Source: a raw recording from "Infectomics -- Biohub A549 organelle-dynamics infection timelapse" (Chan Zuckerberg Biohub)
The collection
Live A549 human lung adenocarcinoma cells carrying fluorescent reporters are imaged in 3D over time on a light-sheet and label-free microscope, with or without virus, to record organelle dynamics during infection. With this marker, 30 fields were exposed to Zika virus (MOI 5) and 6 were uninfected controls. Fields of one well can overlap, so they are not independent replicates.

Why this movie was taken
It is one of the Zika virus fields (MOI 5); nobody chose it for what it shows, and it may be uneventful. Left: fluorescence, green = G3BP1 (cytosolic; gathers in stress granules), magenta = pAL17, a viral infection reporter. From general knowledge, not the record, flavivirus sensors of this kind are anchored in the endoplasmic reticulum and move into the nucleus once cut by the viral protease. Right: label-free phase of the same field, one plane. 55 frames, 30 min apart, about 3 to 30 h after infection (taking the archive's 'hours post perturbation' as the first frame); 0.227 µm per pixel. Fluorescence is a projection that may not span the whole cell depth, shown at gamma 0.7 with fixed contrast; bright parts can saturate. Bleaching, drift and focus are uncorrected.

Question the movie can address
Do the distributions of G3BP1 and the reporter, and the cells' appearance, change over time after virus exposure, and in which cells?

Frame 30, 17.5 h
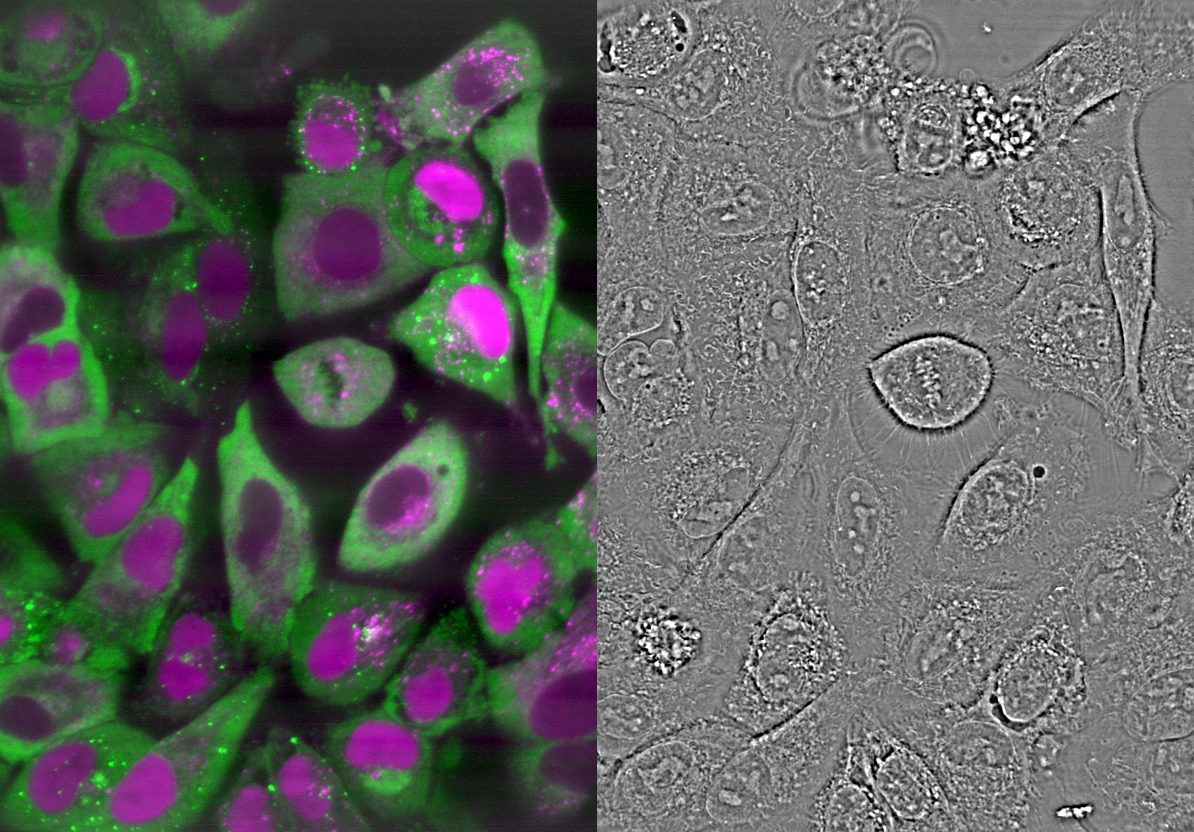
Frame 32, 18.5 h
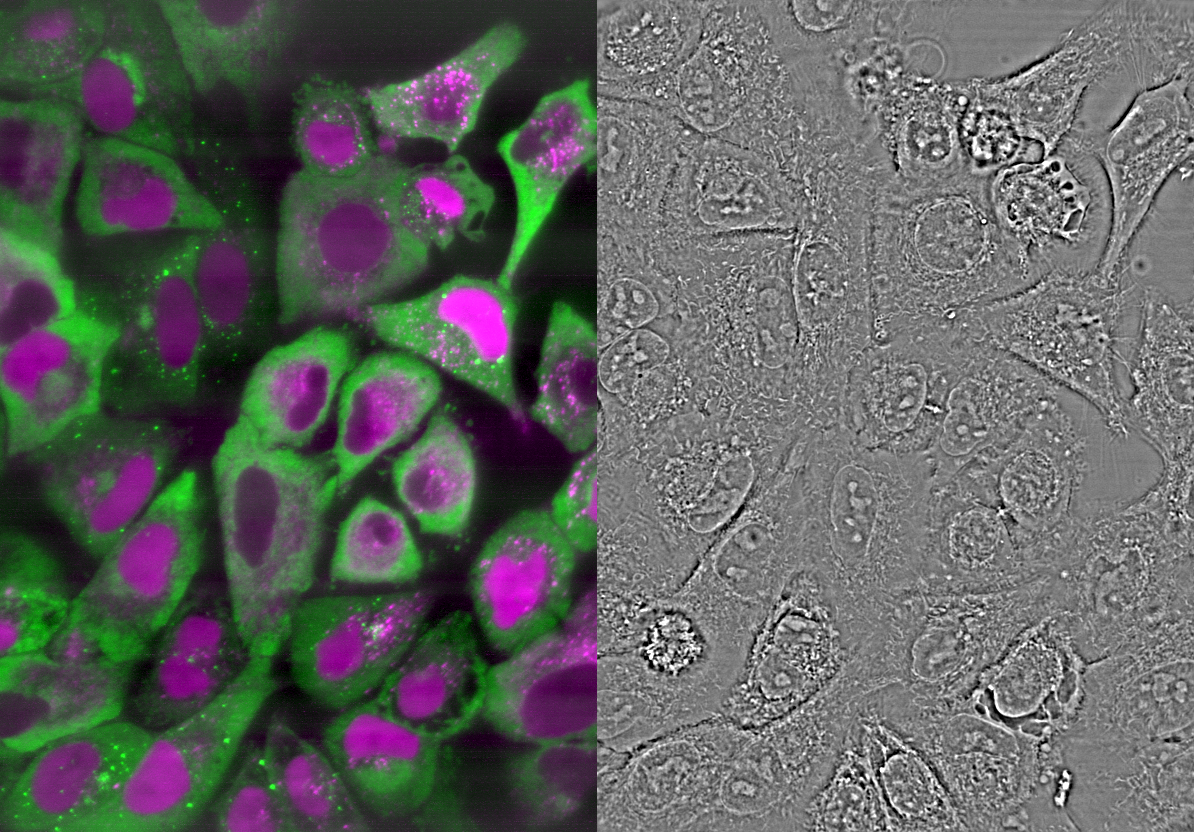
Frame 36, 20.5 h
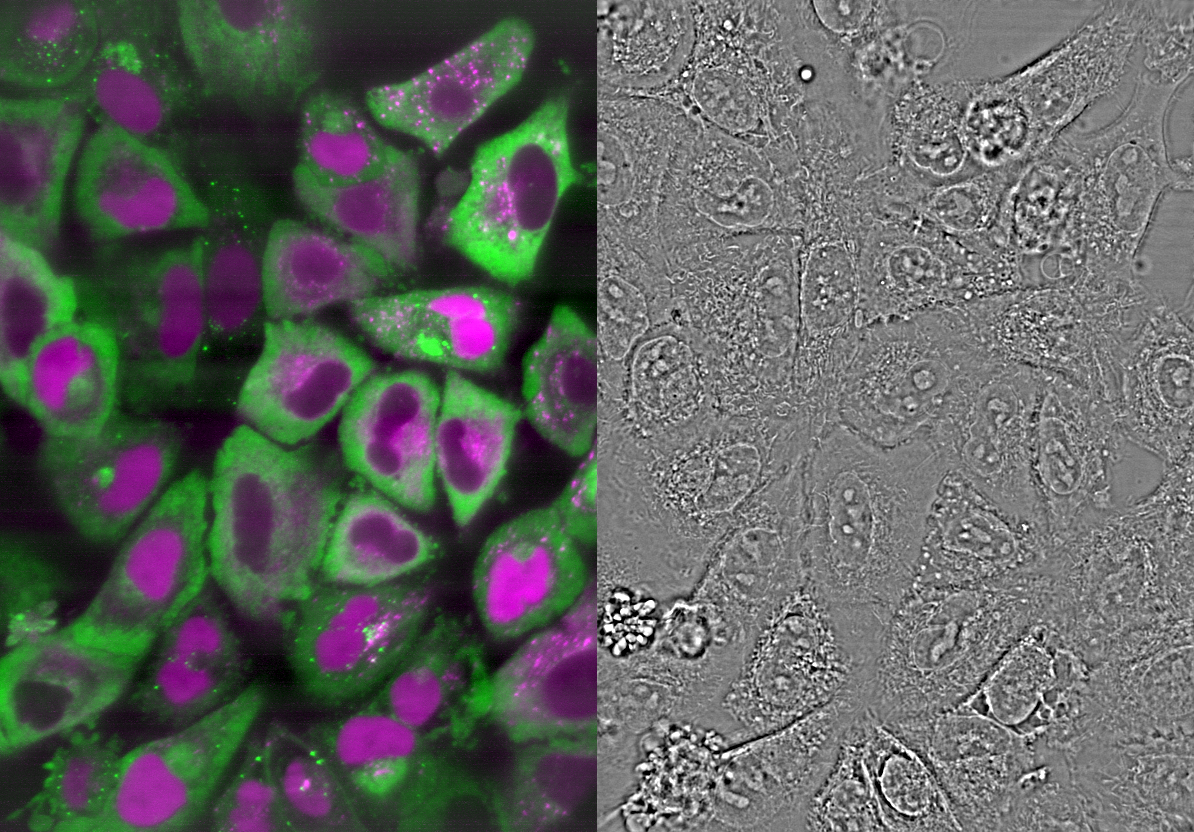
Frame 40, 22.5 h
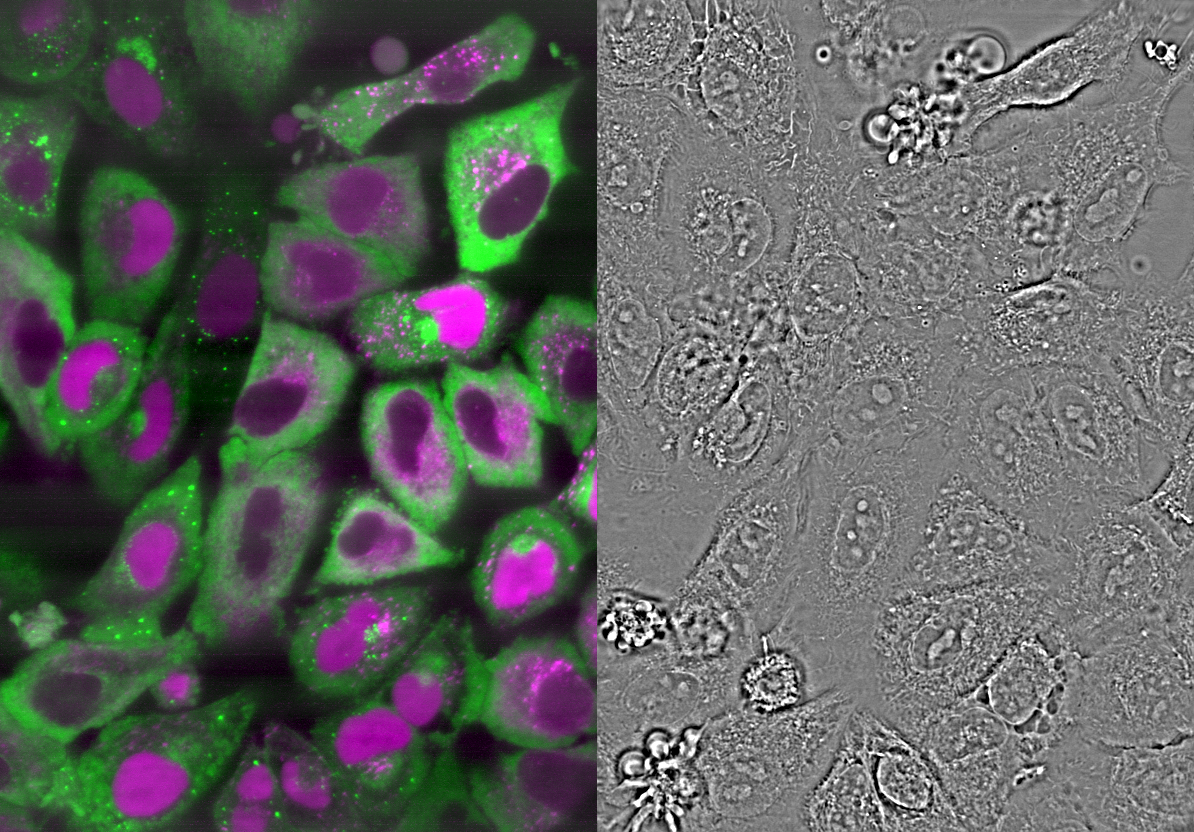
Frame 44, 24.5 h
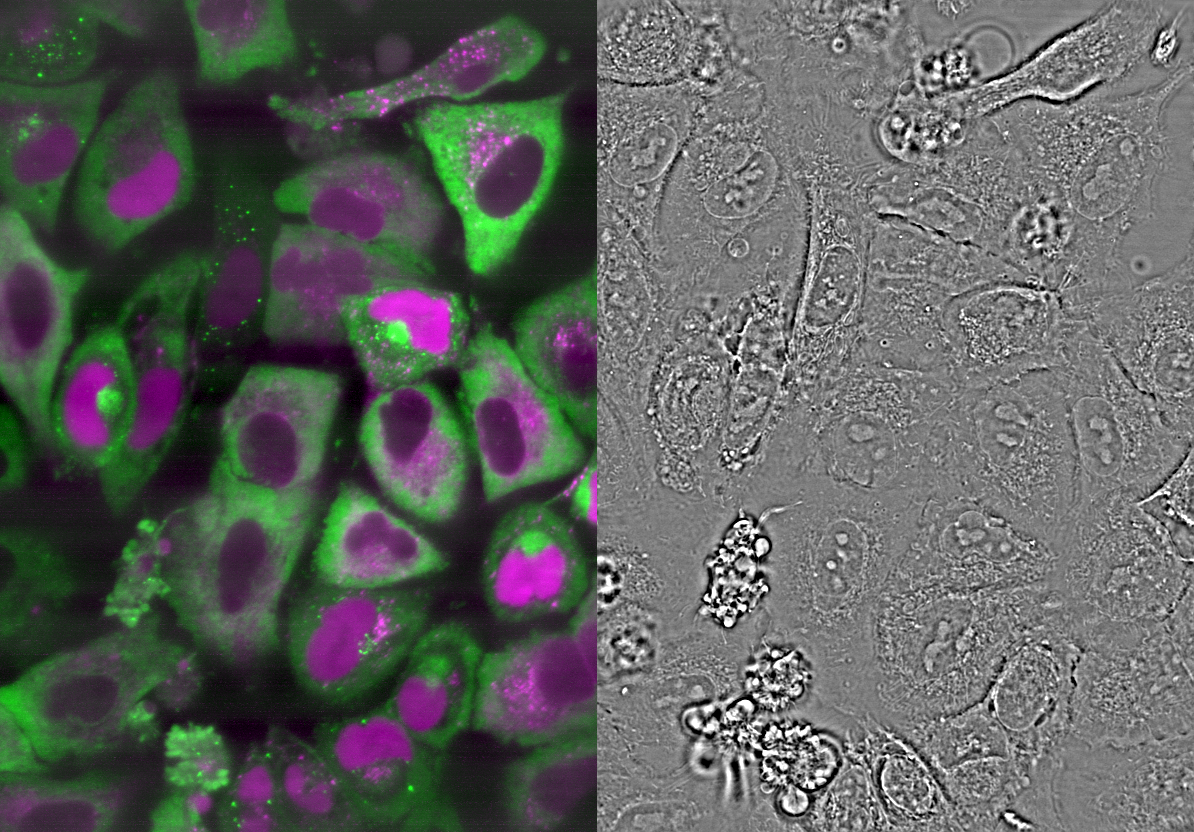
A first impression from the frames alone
The large juxtanuclear G3BP1 clump appears abruptly after the scattered granules have mostly gone. Seen: many G3BP1 puncta at 13.0 h become fewer and coarser by 15-17.5 h, then are much reduced at 18.5-19.5 h. A single large clump is present by 20.0-20.5 h, as the nucleus turns bilobed, and lasts to 25.0 h. The low-granule interval argues against simple coarsening of the earlier granules, which the notes proposed. Inference: this may be a second, distinct assembly drawing on diffuse G3BP1, nucleated at a new site. Transport of dispersed small granules in under an hour remains an alternative.

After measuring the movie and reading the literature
A large G3BP1 mass appears beside the nucleus
In one Zika-exposed cell, scattered granules of the stress protein G3BP1 became few and small, and within one 30-minute frame a much larger mass of the same protein appeared beside the nucleus, with about four times the condensed signal visible just before.

First, what could not be tested: 3D mass balance, minute-scale motion, material exchange, and the identity of the site. The claim that survives concerns one cell.

In that cell scattered G3BP1 granules appear at 13 h, when the infection reporter is already nuclear, and dwindle over six hours. Between 19.5 and 20.0 h a mass of about 18 µm² appears in the hollow of the nucleus and grows to about 30 µm² by 21.5 h. The first reader described this correctly, with two amendments: granules never vanish entirely, and a haze with fine puncta already marks the site at 19.5 h. "A new site" is therefore too strong.

Is the mass the old granules gathered up? Condensed signal fell from 273 units to 50, then jumped to 202 in one frame and reached 363. Granules visible just before hold too little, and some stay unfused beside the mass. This favours a further assembly. But the diffuse pool did not fall during the jump (0.403 both times), only later, to 0.353, and it had already fallen from 0.478 to 0.403 while granules shrank. The budget is therefore not closed. The projection could have produced part of this: material outside the projected depth may have hidden granules or entered view. It would not easily explain continued growth for 1.5 h.

The sequence repeats in 0 of 3 other cells followed. In C5 and D5 mass and granules arise together; in C5 the masses later break into fine puncta as granules return. In B6 a faint body precedes the granules, dims from 0.67 to 0.36 in the frame after the burst, then rises to about 0.93 as granules fade. A juxtanuclear body is thus common to 4 of 5 Zika movies, but its timing relative to granules varies. None was recognised in one uninfected movie by eye; two automatic counts could not confirm that.

Cell failure is a serious rival for the cause: the main cell dies about five hours later and two mass-bearing D5 cells die soon after forming theirs, though the B6 cell persists to the end.

Perinuclear G3BP1 in Zika infection is known: it colocalises with dsRNA in Huh7 cells (PMC6613768). In A549 cells, the closest match, it was reported not to enrich in replication organelles (PMC10830107), so my placement of the mass at the replication area is only an inference. Left as new, within a limited search, is the time course in a living cell.

Verdict: observation confirmed; second-assembly reading partly supported, about 50%.

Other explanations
1. Gathering of dispersed granules and fine puncta, about 15% as main source. For: puncta cluster at the site at 19.5 h; C5 shows puncta and mass can interconvert; no diffuse loss at the jump. Against: fourfold visible gain, unfused neighbours.
2. Redistribution in depth, about 15%: material outside the projected slab came into view. For: the projection may not span the cell, the nucleus changes shape, and the diffuse signal does not fall at the jump. Against: growth continues for 1.5 h at a site with a precursor.
3. Aggregation in a failing cell, about 18%; as a cause it can overlap with the best explanation. For: the main cell dies about 5 h later, and two mass-bearing cells in D5 die by frames 29 and 35; cells vacuolate; the tagged protein may be overexpressed. Against: the B6 cell still stands about 4.5 h after its mass brightens, and the C5 cell is intact 2.5 h after its masses break up.
4. Display artefact (saturation, gamma, bleed-through), about 2%: linearised areas and the reporter channel argue against it.

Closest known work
NEAREST OPENED: PMC10830107 (passages). A549 cells with Zika or West Nile virus, fixed at 24 h. Same: cell line and virus; about 10% of Zika-infected cells have stress granules; G3BP1 can form assemblies with viral RNA after hippuristanol, and some after pateamine A. Differs: without drugs, G3BP1 did not enrich in replication organelles and viral RNA was depleted from granules. That speaks against my inference about the site. Left as new: the time course in one living cell.
- PMC6613768 (passages): Zika in Huh7 cells, fixed, MOI 5, one day. Same: G3BP1 strongly colocalises with dsRNA; about 10% of cells have granules (by TIA-1). Differs: fixed, no sequence in one cell. Perinuclear G3BP1 enrichment in Zika infection is therefore not itself new.
- PMC10754076 (abstract only): live imaging of flavivirus replication compartments converging near the nucleus; follows ER and viral components.
- PMC8857493 (abstract only): VCP-NPL4 and stress granule disassembly in Japanese encephalitis virus infection.
- PMC12282152 (abstract only): an arterivirus recruits G3BP1 to replication sites without true stress granules.

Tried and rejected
- First per-cell script and first census gave no output, probably timed out; rerun in faster form.
- Automatic mass census failed: 6-20 objects per frame in the uninfected movie, as many as in infected ones. The second version failed too, 17-34 in uninfected. Absence in controls therefore rests on looking at one movie.
- Small-spot counts did differ: infected movies 33-54 at the first sampled frame, peaks of 165-234; uninfected 44-81. This concerns granules, not the mass.
- Box measurements in C5 and B6 were contaminated by movement and neighbours; replaced by body-centred ones. Peripheral granule counts in a check were unusable (42 in a granule-free cell), so granule timing in C5 and B6 is by eye.
- The B6 contrast ratio is partly driven by a falling cytosol (0.40 to 0.24 before the burst), so I quote brightness as well.
- Reciprocity of mass and granules as a general rule was dropped: 2 of 3 other followed cells show them rising together.
- Other uninfected fields were not opened; how often each sequence occurs was not counted.

